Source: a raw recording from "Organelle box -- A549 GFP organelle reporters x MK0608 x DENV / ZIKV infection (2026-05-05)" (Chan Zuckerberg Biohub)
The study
Live A549 human lung adenocarcinoma cells carrying one GFP organelle marker and one mCherry virus reporter are imaged with or without dengue or Zika virus, in DMSO (vehicle) or MK-0608, an inhibitor of viral genome replication.

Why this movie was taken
It is one of many fields collected to compare conditions; nobody chose it for what it shows. Here, well F4: Zika virus plus DMSO. Comparison movies with this marker are uninfected, with DMSO (F2) or 30 µM MK-0608 (F3). Top left: GFP-TOMM20 (mitochondrial outer membrane). Top right: label-free phase, one plane. Bottom left: mCherry pAL17, a ZIKV translocation sensor; from general knowledge, such sensors are anchored in the ER and move into the nucleus if cut by the viral protease. Bottom right: merge, GFP green, mCherry magenta. Spinning-disk confocal, 0.353 µm per pixel. Only 4 frames, at 0, 6, 12 and 18 h after the first; filming began a few hours after virus was added, dose not given. GFP is a maximum projection that may not span the cells' depth. Fluorescence is shown at gamma 0.7 with fixed contrast; bright parts can saturate. Bleaching, drift and focus are uncorrected. Cells can move, divide or detach unseen between frames.

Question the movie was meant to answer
Do sensor location, mitochondria or cell appearance change over 18 h in the Zika-infected well, and in which cells?

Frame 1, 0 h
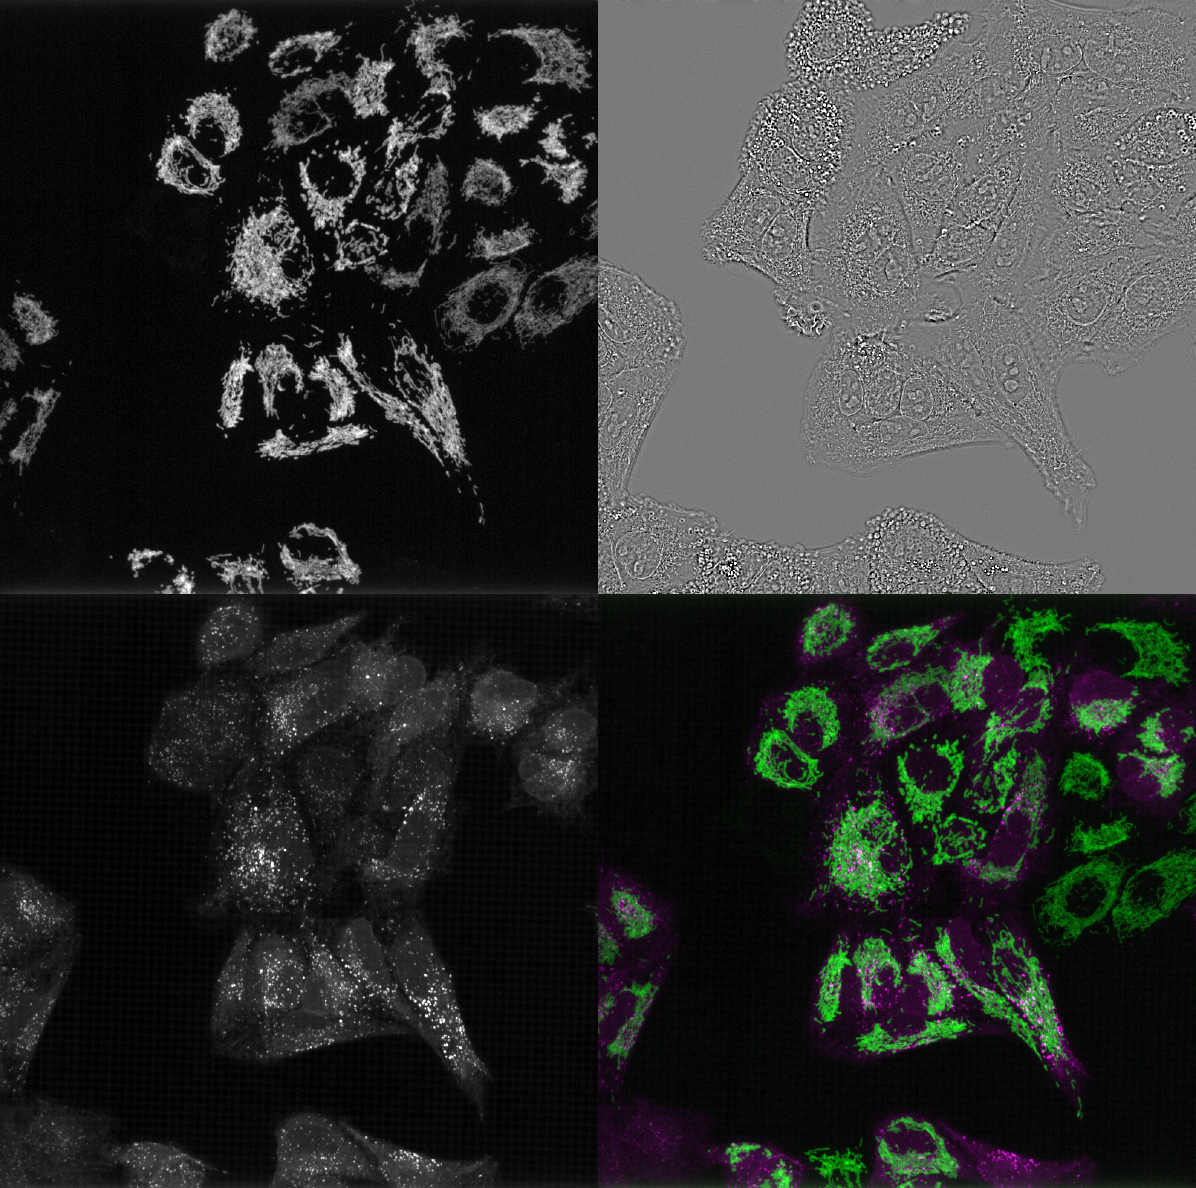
These A549 cells form a spread, attached epithelial island, a few hours into exposure to Zika virus with no drug to block genome replication. In flaviviruses generally, the incoming RNA genome is translated at the ER into a polyprotein, which the viral NS2B-NS3 protease helps cut, and replication follows in remodelled ER membrane. The sensor exploits that protease: cleavage should free mCherry from the ER to enter the nucleus, so nuclear gain would report viral translation in individual cells.

The mitochondria look healthy in shape. TOMM20 outlines threads and short rods gathered around or beside nuclei and extending along the elongated cells, with no general collapse into fragments. Phase shows flat cells with clear nuclei and nucleoli, although some cells at the island's edges are packed with refractile granules, perhaps lipid droplets or vesicles.

The sensor varies widely between cells and is barely detectable in several on the right, which therefore cannot report infection. Elsewhere it is diffuse with bright puncta, probably sensor held in lysosomes or aggregates. A few nuclei toward the upper right already match or exceed their cytoplasm. That could be early cleavage, but uncut leakage or cell thickness could also explain it, so each cell's later change matters most.

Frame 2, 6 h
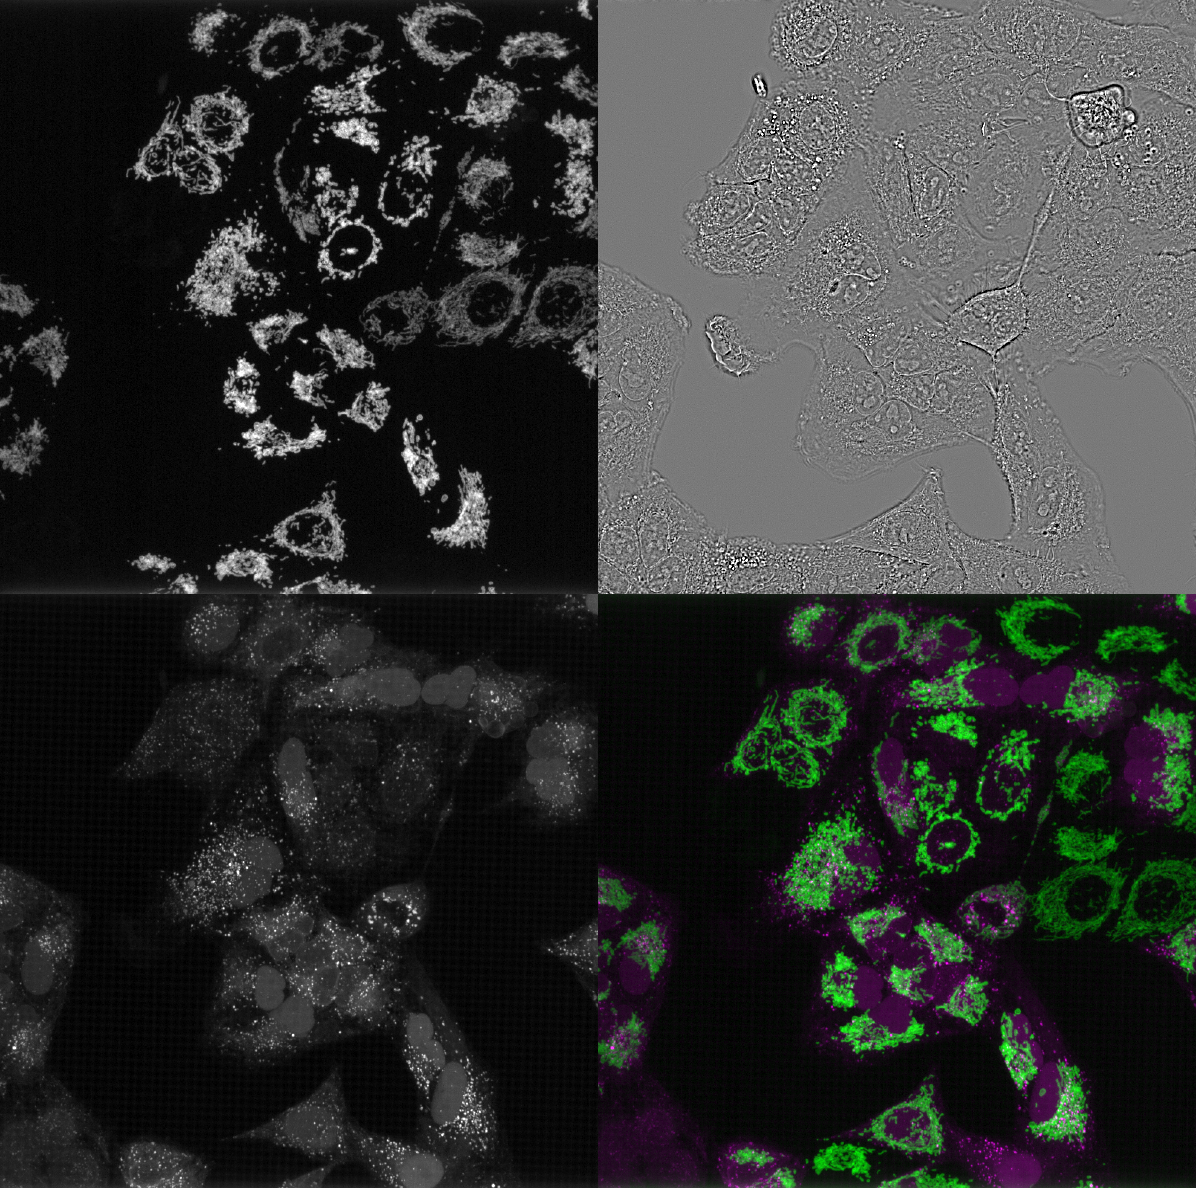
Viral protease is probably now active in some of these cells. Sensor fills clearly outlined nuclei that exceed their own cytoplasm across the top of the island, in its lower cluster, in the elongated pair at its edge and in the left-hand neighbours. The clearest are about three to four times their surroundings, only slightly above the most nuclear-looking cells in uninfected fields at this time, so the group gain is more convincing than any single weak nucleus. In cells carrying a similar sensor for dengue, nuclear gain began about 8 hours after infection and mock-infected cells showed none (PMC9640912). The nuclei already bright at 0 h remain uncertain, because uninfected nuclei can look the same.

Mitochondria are changing too, but unevenly. In the elongated pair, long aligned threads have become compact clusters beside sensor-filled nuclei, and several central cells hold short, swollen-looking pieces. One of these, with mitochondria ringing its nucleus, has too little sensor to judge infection. The upper-left group and right-hand cells, without clear nuclear sensor, keep threads.

One cell has contracted, trailing a thin process, yet its nucleus excludes sensor, so contraction need not mean cleavage. Refractile, retracted bodies elsewhere could be dying or, less likely, dividing.

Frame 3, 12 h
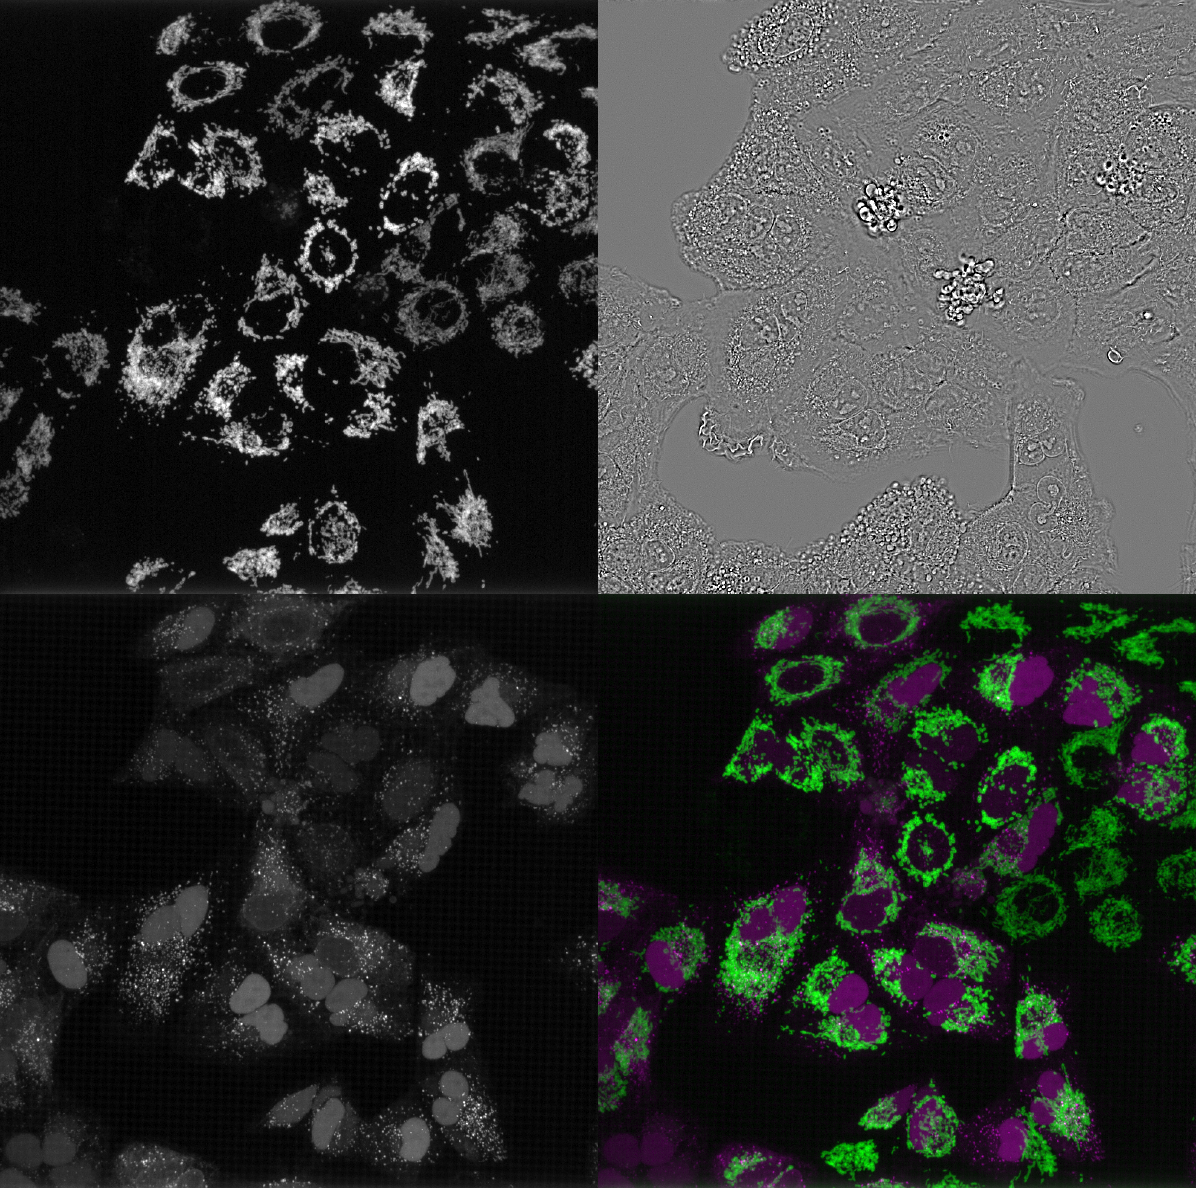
Sensor cleavage has clearly advanced. Nuclei across the top of the island, in its lower cluster and along its left side now stand out strongly, the brightest seven to nine times their surroundings, so mCherry is building up in nuclei without a matching cell-wide rise. Uninfected fields at the same time show no nuclei above three times, so leakage does not explain it; continuing viral translation and protease activity does.

At least two cells have probably died by apoptosis, leaving blebbed clusters with only faint sensor and TOMM20. One lies near the contracted cell, whose nucleus excluded sensor at 6 h; the other lies near where an elongated, sensor-filled nucleus was. Cells move too far in six hours to fix either identity. At the lower edge, cells with sensor-filled nuclei are packed with rounded vesicles. Zika can cause ER-derived vacuoles (PMC6971992), but this edge was already granular at 0 h and uninfected edge cells look similar, so the vesicles do not mark infection.

Mitochondria have become shorter and coarser in many cells. Of the central cells with short, swollen-looking mitochondria, at least three now show weak but distinct nuclear sensor, so low expression may have hidden their infection. The ringed cell remains unclear. The upper-left group also has coarser pieces while its nuclear sensor is only beginning to rise. Some right-hand cells keep fine threads, but others beside them hold short pieces.

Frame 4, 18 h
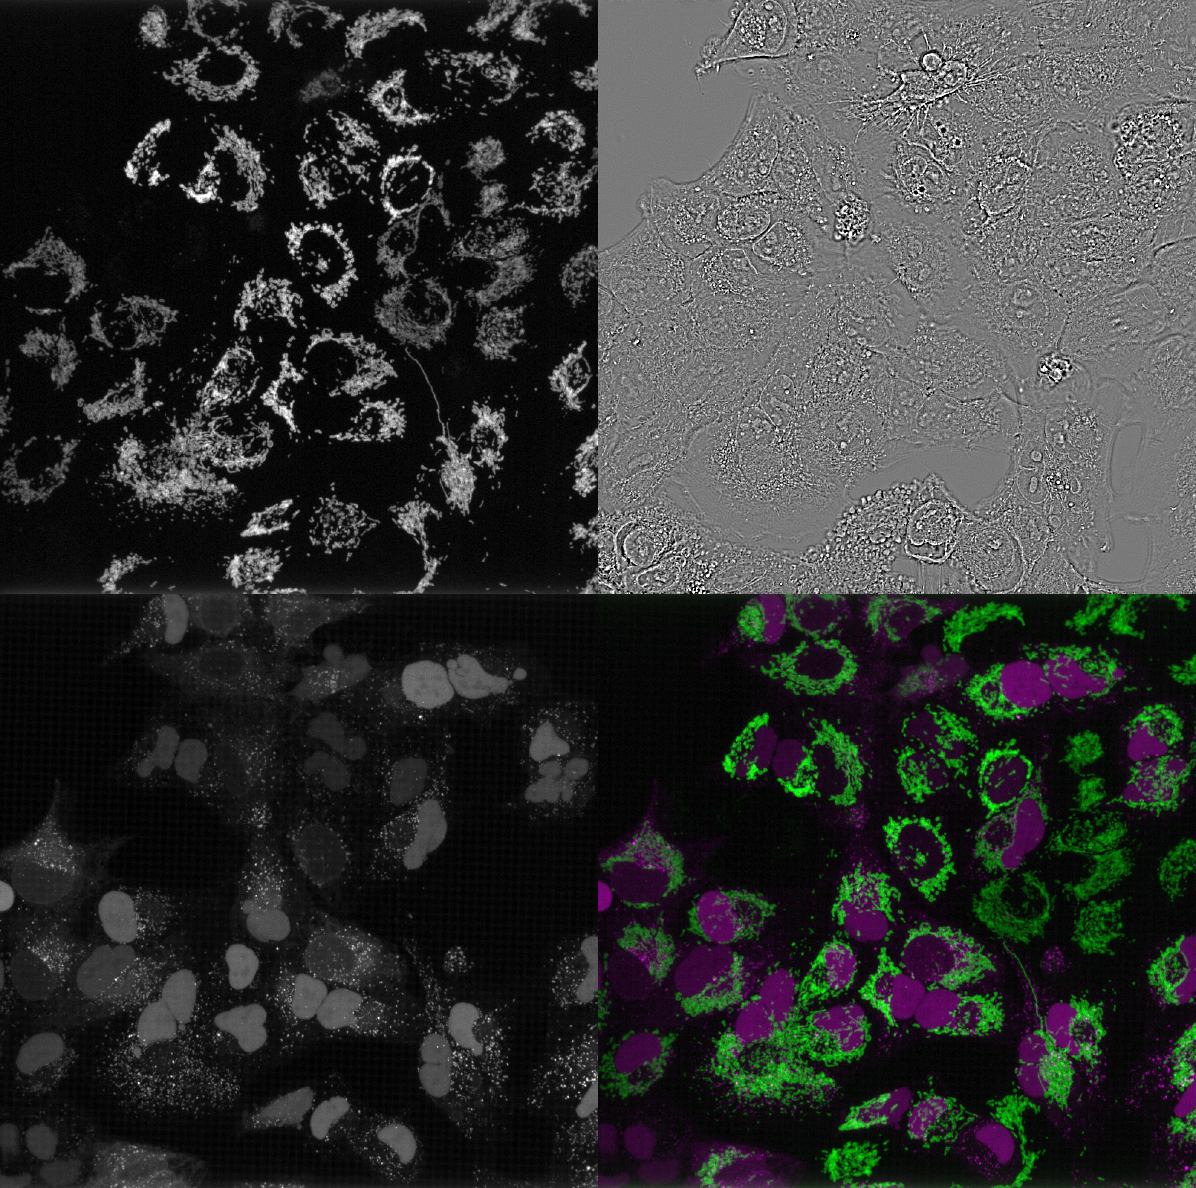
Sensor cleavage is reaching more of the island. The upper-left pair, whose mitochondria had already coarsened and whose nuclear sensor was only beginning to rise at 12 h, now has nuclei three to five times their surroundings, and a central cell whose nucleus was faint is now strongly filled. Uninfected fields show no comparable gain, so this staggered rise fits cells infected at different times or slow virus production rather than leakage. Several sensor-filled nuclei are lobed or indented; remodelled ER beside the nucleus might do this, but uninfected cells here also include lobed nuclei.

One upper cell with a filled nucleus at 12 h has probably collapsed: a contracted, blebbed body with retraction fibres and faint TOMM20 now lies there. At the lower edge, a vesicle-packed cell with a filled, curved nucleus has drawn in behind a sharp refractile border. Trouble following a positive sensor is suggestive of virus damage, but not proof.

Most sensor-positive cells survive. The large left-hand binucleate cell has spread toward the gap, scattering mitochondria outward, and an elongated cell holds mitochondria in a long, thin process. Among right-hand cells without usable sensor, one keeps a network of fine threads while its neighbours hold mostly short rods and dots. The ringed cell's mitochondria remain short and swollen-looking, with no rise in its nuclear sensor, so mitochondrial shape alone does not mark infection.

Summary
In flaviviruses generally, ER-translated viral RNA produces the protease NS2B-NS3. The sensor turns that protease's activity into nuclear mCherry. At 0 h most A549 cells held sensor in cytoplasm and puncta, with a few nuclei already equal to or brighter than the cytoplasm, as in uninfected cells, and mitochondria were mostly threads and rods. By 6 h many nuclei exceeded their own cytoplasm. By 12 h the brightest were seven to nine times their surroundings, and by 18 h further cells had gained nuclear sensor, including the upper-left pair. This staggered gain probably reflects viral translation starting or building up at different times.

Mitochondria changed from 6 h, compacting beside some sensor-filled nuclei and becoming shorter and coarser in many cells by 12–18 h. Several low-sensor central cells with short, swollen-looking pieces later showed weak nuclear sensor too. At least two cells had probably died by apoptosis by 12 h, and another had probably collapsed by 18 h. Most sensor-positive cells stayed attached, and the cells had narrowed the gap in the island by 18 h, so cell death was limited in this period.

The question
Largely answered for the sensor. Isolated nuclei more than three times brighter than their surroundings rose from none at 0 h to about 15 at 12 h and 22 at 18 h (a minimum, since touching nuclei were often missed). A second Zika field rose alike (none, 13, 23), while three uninfected DMSO fields and one with MK-0608 never had more than three. Leakage or imaging stress therefore cannot explain the gain, which appears in the upper, lower, left-hand and lower-edge groups. Right-hand cells have sensor at background and cannot be scored. Mitochondria shift modestly toward short, rounded pieces: the share of separate TOMM20 objects that are small and rounded rose from 0.44 to 0.54, against little or no rise without virus. In other Zika-infected cells mitochondria also fragment (PMC7381349), but here the cell-by-cell match is loose. Edge granules and lobed nuclei also occur without virus. No blebbed clusters as clear as these were found in the three uninfected DMSO fields, but few deaths and uncertain identities across six-hour gaps leave their cause open. One well per condition also limits the comparison.

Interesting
1. Nuclei of the right-hand sensor-positive pair look rounded at 6 h, lobed at 12 h and more divided at 18 h, with vesicles nearby, some already present at 0 h. Viral ER remodelling may deform them; but lobed nuclei also occur in the uninfected well, and abnormal division or early death are possible. Moderately sure of the shape change, unsure of the cause. Image ER, lamin and double-stranded RNA every 10 minutes, with F2.

2. The ringed cell keeps mitochondria around its nucleus, with a TOMM20 spot inside the nuclear outline at 6, 12 and 18 h. Mitochondria may occupy a nuclear fold, or simply lie above or below it. Confident of the pattern, unsure of depth or infection. Use z-stacks with a nuclear-envelope marker, then stain viral antigen.

3. The collapsed upper cell at 18 h carries less sensor than the filled nucleus probably belonging to it at 12 h. Dying cells may lose freed mCherry, making late counts miss infected cells. Low confidence, because identity is inferred. Track frequently with a membrane-permeability dye and a caspase reporter.

